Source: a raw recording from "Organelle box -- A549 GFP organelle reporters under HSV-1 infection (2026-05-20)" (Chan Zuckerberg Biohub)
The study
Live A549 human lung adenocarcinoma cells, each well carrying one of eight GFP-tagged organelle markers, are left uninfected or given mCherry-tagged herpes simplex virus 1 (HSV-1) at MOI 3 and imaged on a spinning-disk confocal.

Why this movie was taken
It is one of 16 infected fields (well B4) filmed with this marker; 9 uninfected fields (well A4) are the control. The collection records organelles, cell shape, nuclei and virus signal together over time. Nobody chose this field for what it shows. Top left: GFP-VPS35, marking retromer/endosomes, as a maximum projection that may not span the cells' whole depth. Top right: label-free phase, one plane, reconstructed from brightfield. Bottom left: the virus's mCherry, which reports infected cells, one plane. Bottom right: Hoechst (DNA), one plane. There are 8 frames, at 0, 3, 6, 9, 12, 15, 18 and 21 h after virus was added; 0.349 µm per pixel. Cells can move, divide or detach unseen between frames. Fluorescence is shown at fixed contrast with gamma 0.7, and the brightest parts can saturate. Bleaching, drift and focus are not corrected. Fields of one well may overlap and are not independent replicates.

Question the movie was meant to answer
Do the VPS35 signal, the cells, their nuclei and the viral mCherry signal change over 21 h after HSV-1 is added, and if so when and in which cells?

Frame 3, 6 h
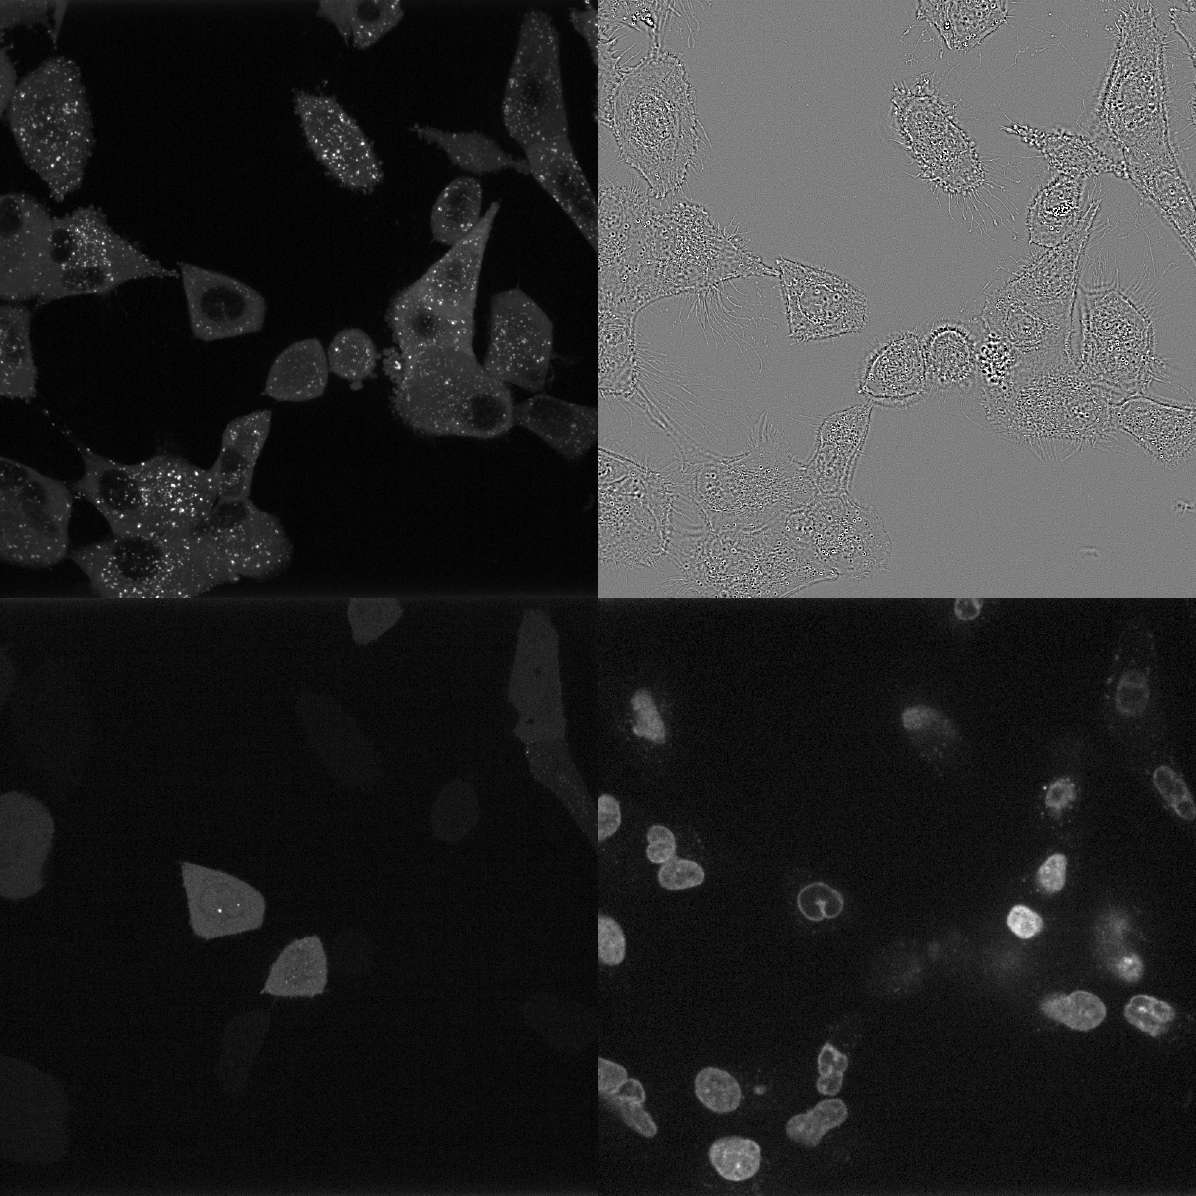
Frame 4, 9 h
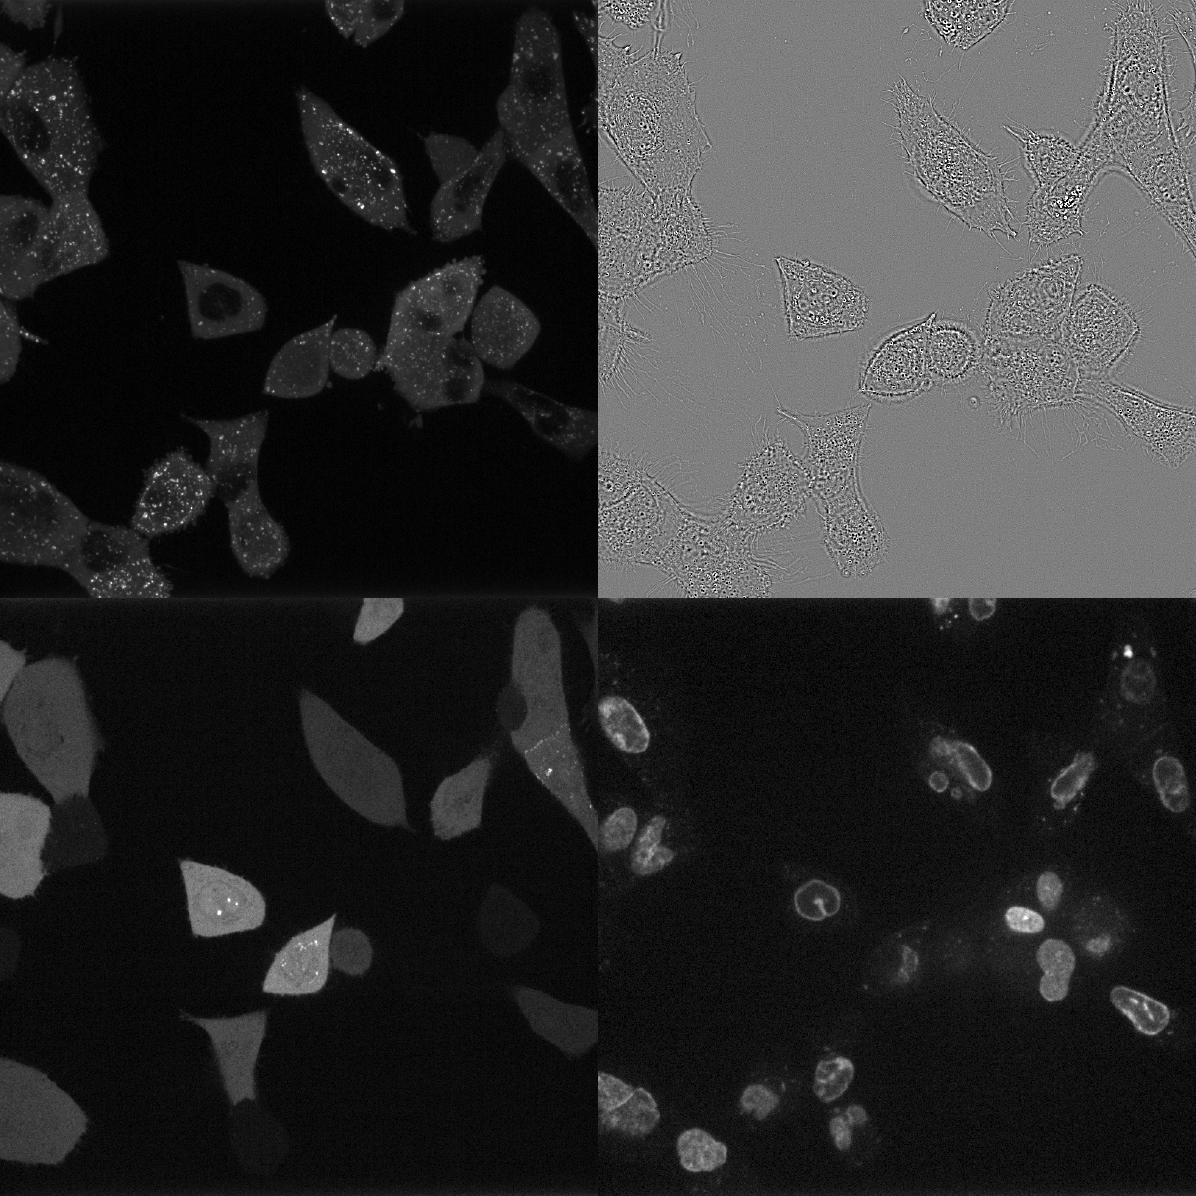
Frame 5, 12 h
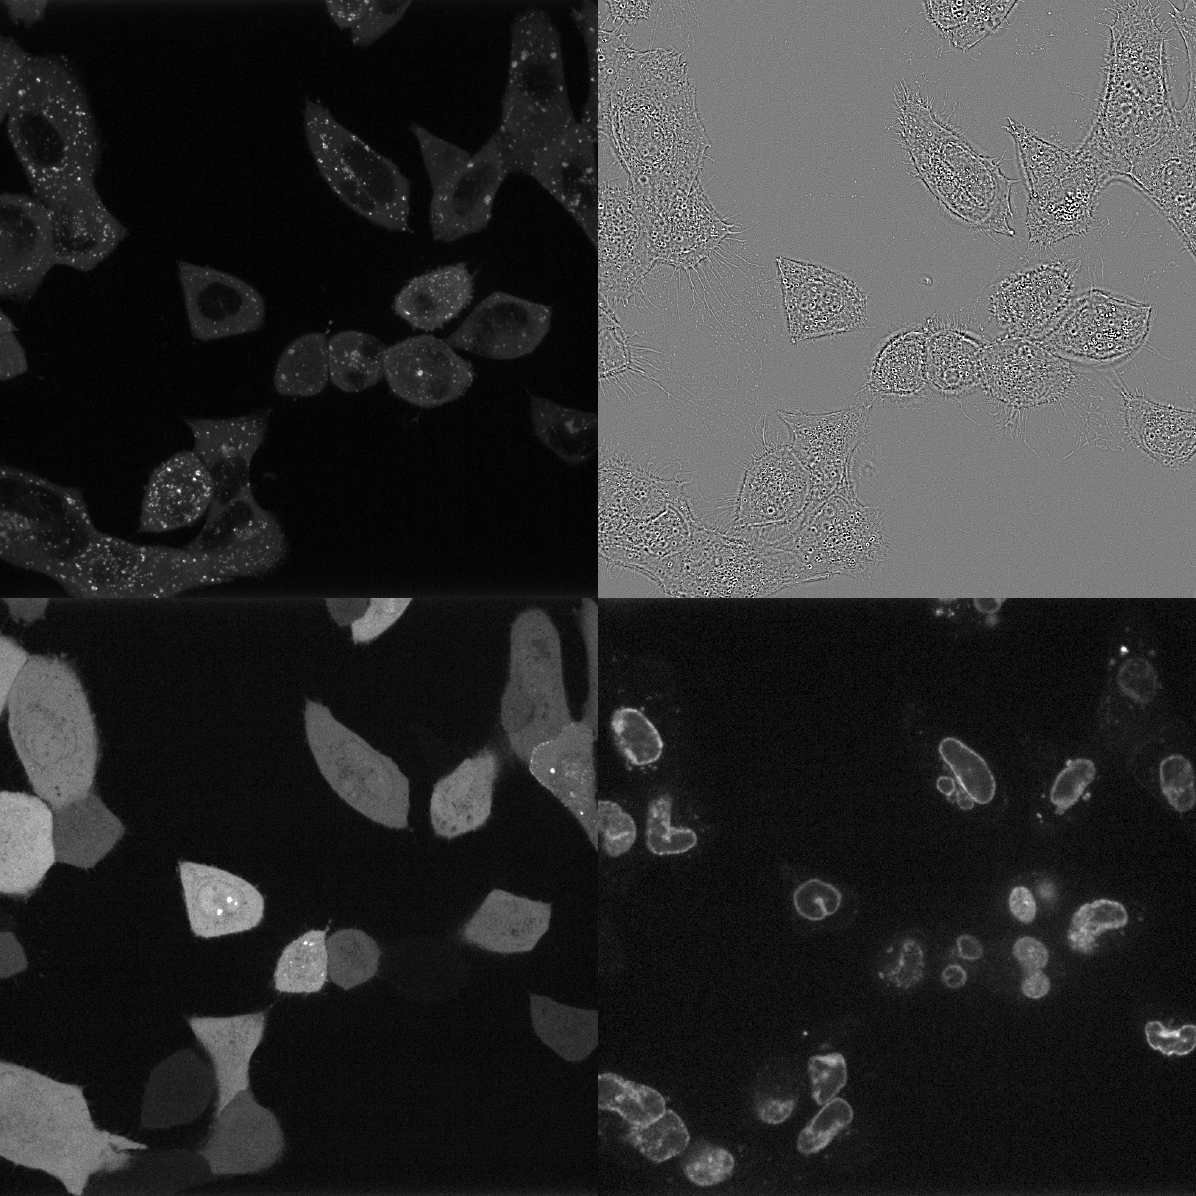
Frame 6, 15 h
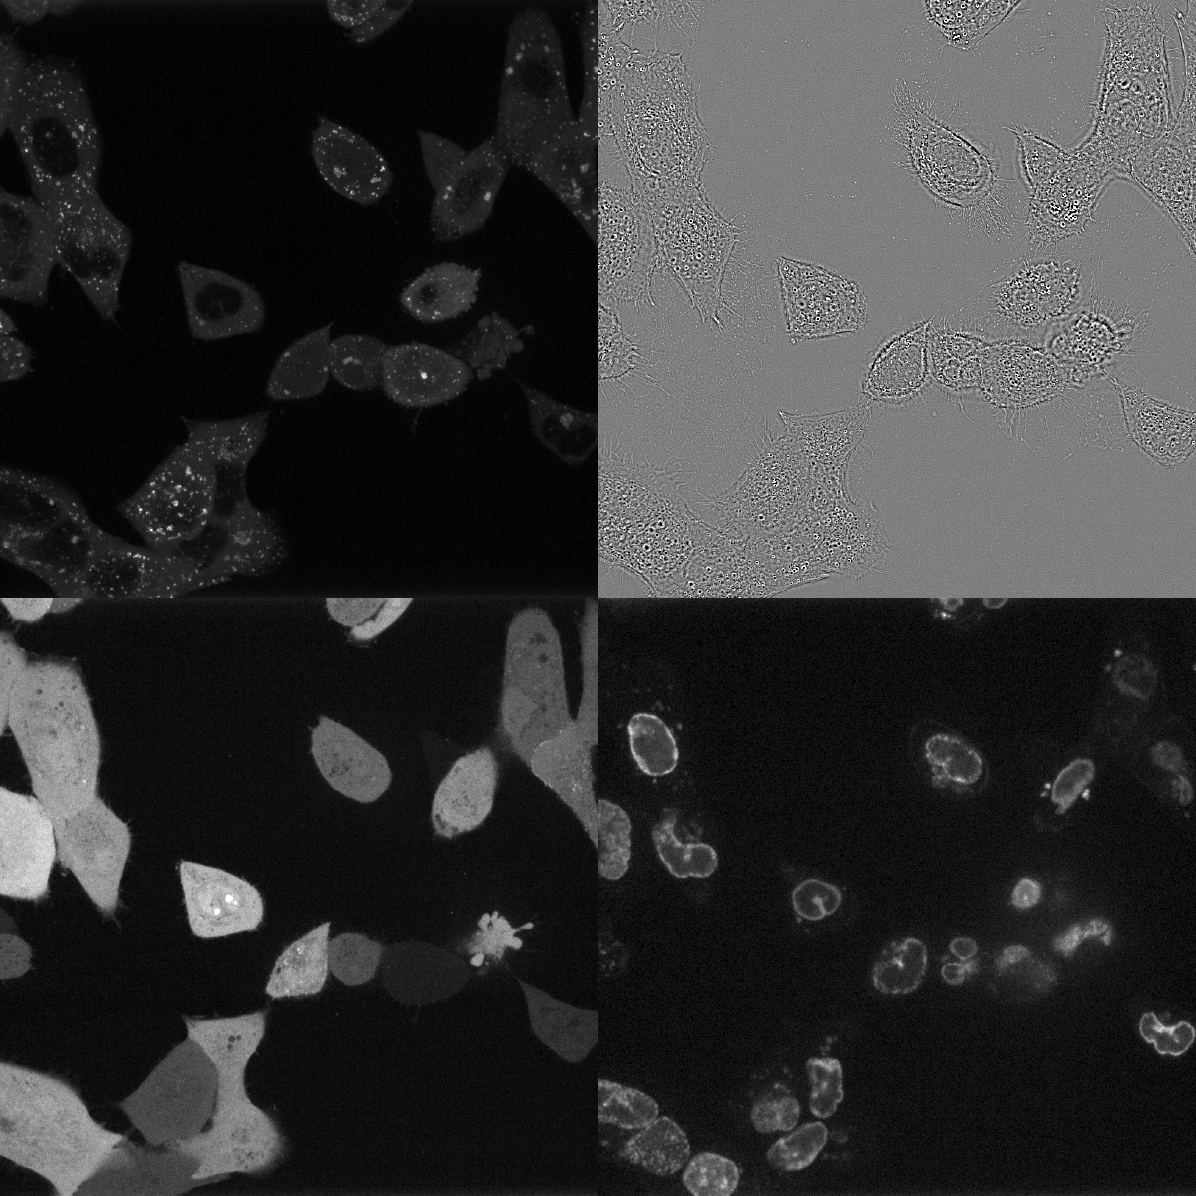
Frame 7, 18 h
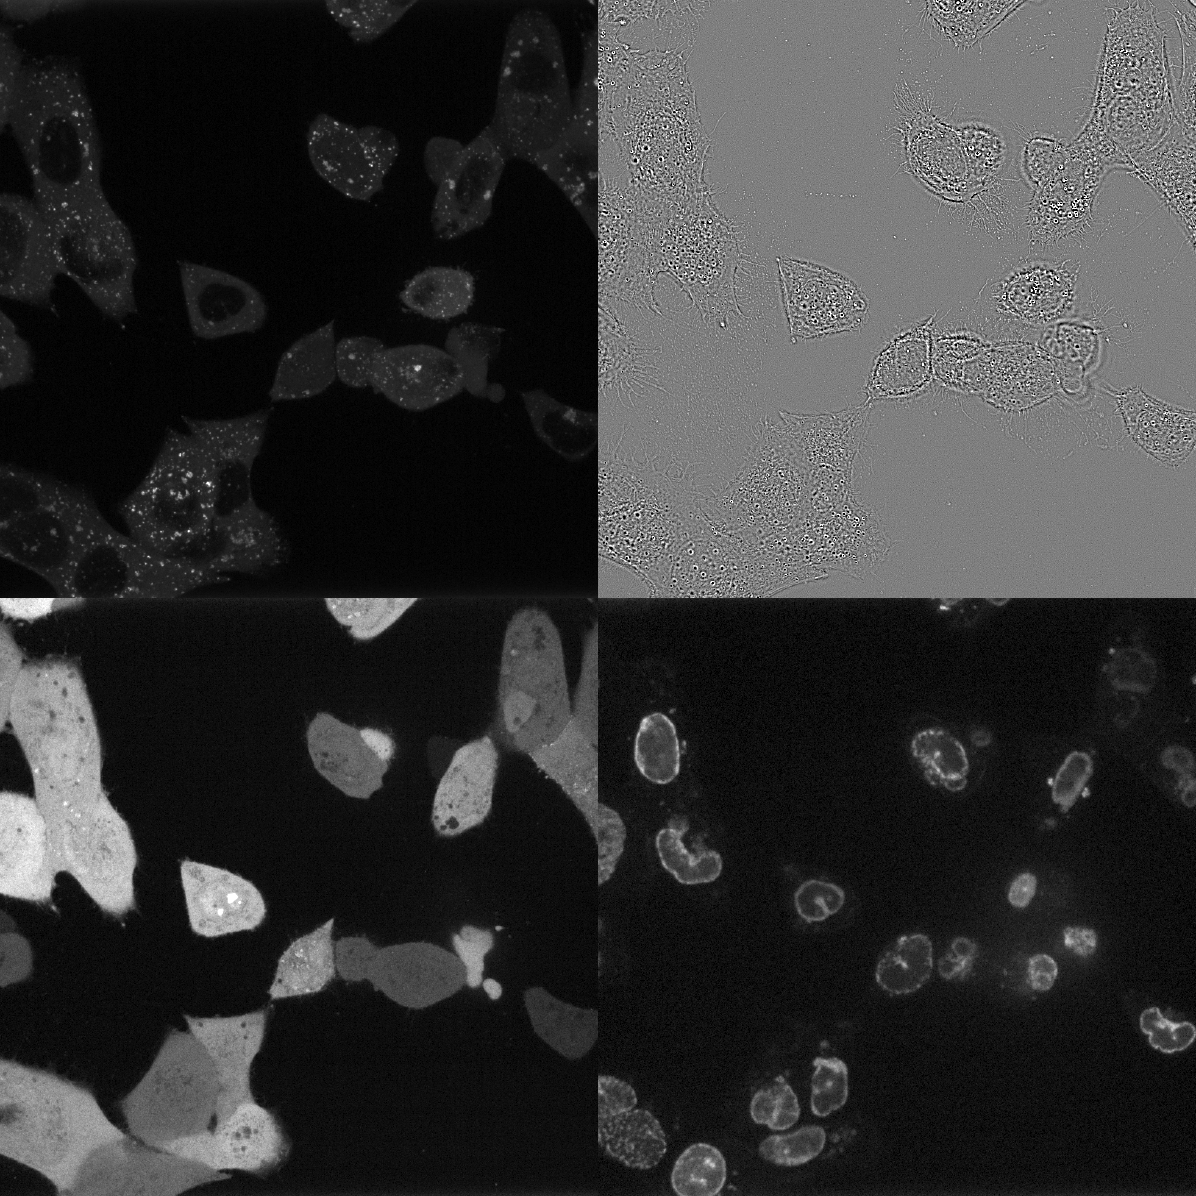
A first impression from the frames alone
A few nuclear mCherry foci appear early and grow for 15 h without the cell dying. Two tiny foci are present in the DNA-emptied nucleus at 6 h, about three at 9 h, and the same few sites become large and very bright by 21 h. Growth at a fixed small number of sites suggests a condensate or capsid-rich assembly that recruits or fuses rather than new sites forming continually (inference). The neighbour that expresses equally early carries many small, mainly perinuclear foci instead, so the pattern is not set by expression level alone. The tagged protein is not named.

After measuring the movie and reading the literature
Bright viral-reporter clumps grow inside some infected nuclei
In a few herpes-infected cells (about one clear cell in each of four fields) the virus's red label gathers into bright clumps inside the nucleus; in the cell studied they stay put from 9 to 21 hours while only one of three grows large, and in another cell they break up into many small dots.

What the tag is, whether the foci are solid, liquid or capsid-bearing, and their position in z cannot be tested here: the mCherry channel is one clipped plane every 3 h and the record does not name the fusion. What follows is description first, cause second.

Most A549 cells in this field fill evenly with viral mCherry. One isolated cell, among the first to turn red, also shows bright spots within its nucleus. At 6 h two spots stand 4-6 times above the nucleoplasm and are not clipped; they lie inside the Hoechst rim, clear of a chromatin fold. A third is visible at 9 h. All three hold their places in the registered nucleus, within 0.5-0.8 µm, from 9 to 21 h. The cell keeps its area and goes on gaining mCherry.

The first reader's account of growth needs narrowing. One of three sites becomes large, and it is the one not visible at 6 h: 0.5 to 13 µm2 above the display ceiling, while the two founders grow early and then stall near 2.7 and 0.6 µm2. Since all share one background, the stalled pair argues that clipping did not produce the growth; movement into the plane or unseen merging remains possible. The neighbour is a fair match in mCherry at 6 and 9 h only.

Clear nuclear foci appear in each of three other infected fields, about one cell per field; my automatic counts were too high, as an audit of 14 flagged masks showed. Two uninfected fields have none, which is expected without mCherry. Fates differ. In a B_4_8 trinucleate cell the same set of nuclear foci holds from 9 to 15 h, then breaks up, from 33 objects to 108 by 21 h, with puncta in the cytoplasm and at the cell edge. In B_4_2 two foci at 9 h are gone from those places at 12 h.

The nearest precedent I opened is nuclear aggregation of fluorescent VP26 from about 6 h, judged non-physiological (PMC3432071). I infer aggregation of the tagged product, about 50%. Against it are the whole-cell fill and the B_4_8 break-up, which looks more like assembly and egress of tagged particles (about 22%); against that, most bright cells lack puncta. Replication compartments labelled with ICP4 roam and coalesce (PMC8123221), unlike these. No DNA enrichment was measurable. Lysosomal spots over or under the nucleus are not wholly excluded.

The 'condensate or capsid-rich assembly' reading is therefore untested. The finding is a caution that this reporter is not purely diffuse. Naming the fusion, unclipped z-stacks and ICP8/VP5 staining would decide.

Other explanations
(a) Assembly sites rich in a tagged virion protein (capsid or tegument). For: B_4_8 foci are DNA-poor and give way to many small puncta in the nuclei, cytoplasm and at the cell edge at 18-21 h, as virion egress might. Against: most bright infected cells have no puncta, whereas almost 90% of nuclei held many capsids at 8 h in PMC3432071; whole-cell fill. A mixed virus stock could reconcile these; untested. About 0.22.
(b) Replication compartments or condensates in them. For: round nuclear foci in chromatin-emptied nuclei; broad brighter nuclear areas in a B_4_6 cell. Against: ICP4-labelled compartments move and coalesce with falling number, while these stay, do not visibly merge, and cover a small part of the nucleus. About 0.1.
(c) Lysosomal or autophagic mCherry over, under or in a nuclear fold. For: cytoplasmic puncta are commoner than nuclear (52 outside v 4 inside at 9 h in main, automatic); the nucleus has a fold. Against: foci sit off the fold within the rim; GFP-VPS35 at the foci is 10-16 grey v 11-19 in the ring, not enriched. No z-stack of mCherry. About 0.12.
(d) Display artefact: unsaturated at 6 h, two of three foci stall. About 0.03. Remainder, unknown.

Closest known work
PMC3432071 (opened), nearest: HSV-1 with fluorescent VP26 in Vero/RPE cells. Same: intranuclear aggregates of a virus-encoded fluorescent product, from about 6 h, varying with tag and cell type; the authors call the early ones non-physiological, and they often lack capsids. Differs: fixed cells, known tag, no per-focus live tracking; mRFP-VP26 formed few aggregates. Left as new: only the live history of single foci (one cell growing at a fixed site, one cell breaking up).
PMC8123221 (opened): live ICP4-labelled HSV-1 compartments grow by moving and merging, 6-9 h. Same: nuclear foci enlarge live. Differs: mobile, fusing, ICP4-defined.
PMC2913958 (not opened, abstract only): mutant VP26 capsids aggregate in the nucleus.
PMC2200795 and PMC2991270 (not opened, openings only): HSV-1 nuclear foci with Hsc70, proteasome and ubiquitinated proteins; not tested here.
PMC3931630 (not opened, abstract only): pitfalls of mCherry tags in lysosomes, relevant to cytoplasmic puncta.

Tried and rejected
Median + 6 MAD threshold for foci: fails at 15-21 h because it exceeds the display ceiling; replaced by half-height, 1.4x and saturated area, which agree in direction. Automatic fraction of infected nuclei with foci: withdrawn as a fraction after the visual audit. It also misses the main cell's visible foci at 18-21 h, so late counts are not evidence of loss, though the B_4_8 break-up is seen by eye and by count. My first draft's statement that foci occur 'in a minority of nuclei' with those fractions is replaced by about one clear cell per field. Hoechst enrichment at foci: null against random nuclear positions, and weak because folds disturb it. Phase texture showed no distinct body at the foci (by eye). The first uninfected check had one threshold object at a field edge at 12 h; with edges excluded there are none in two fields.
Raw-data handling: mCherry is a single plane, not a projection, so projection cannot place cytoplasmic spots in the nucleus, but a focus can enter or leave the plane. Downsizing and gamma do not create foci; clipping hides intensity after 9 h. GFP is a projection, so lack of GFP at foci is informative only within its depth.

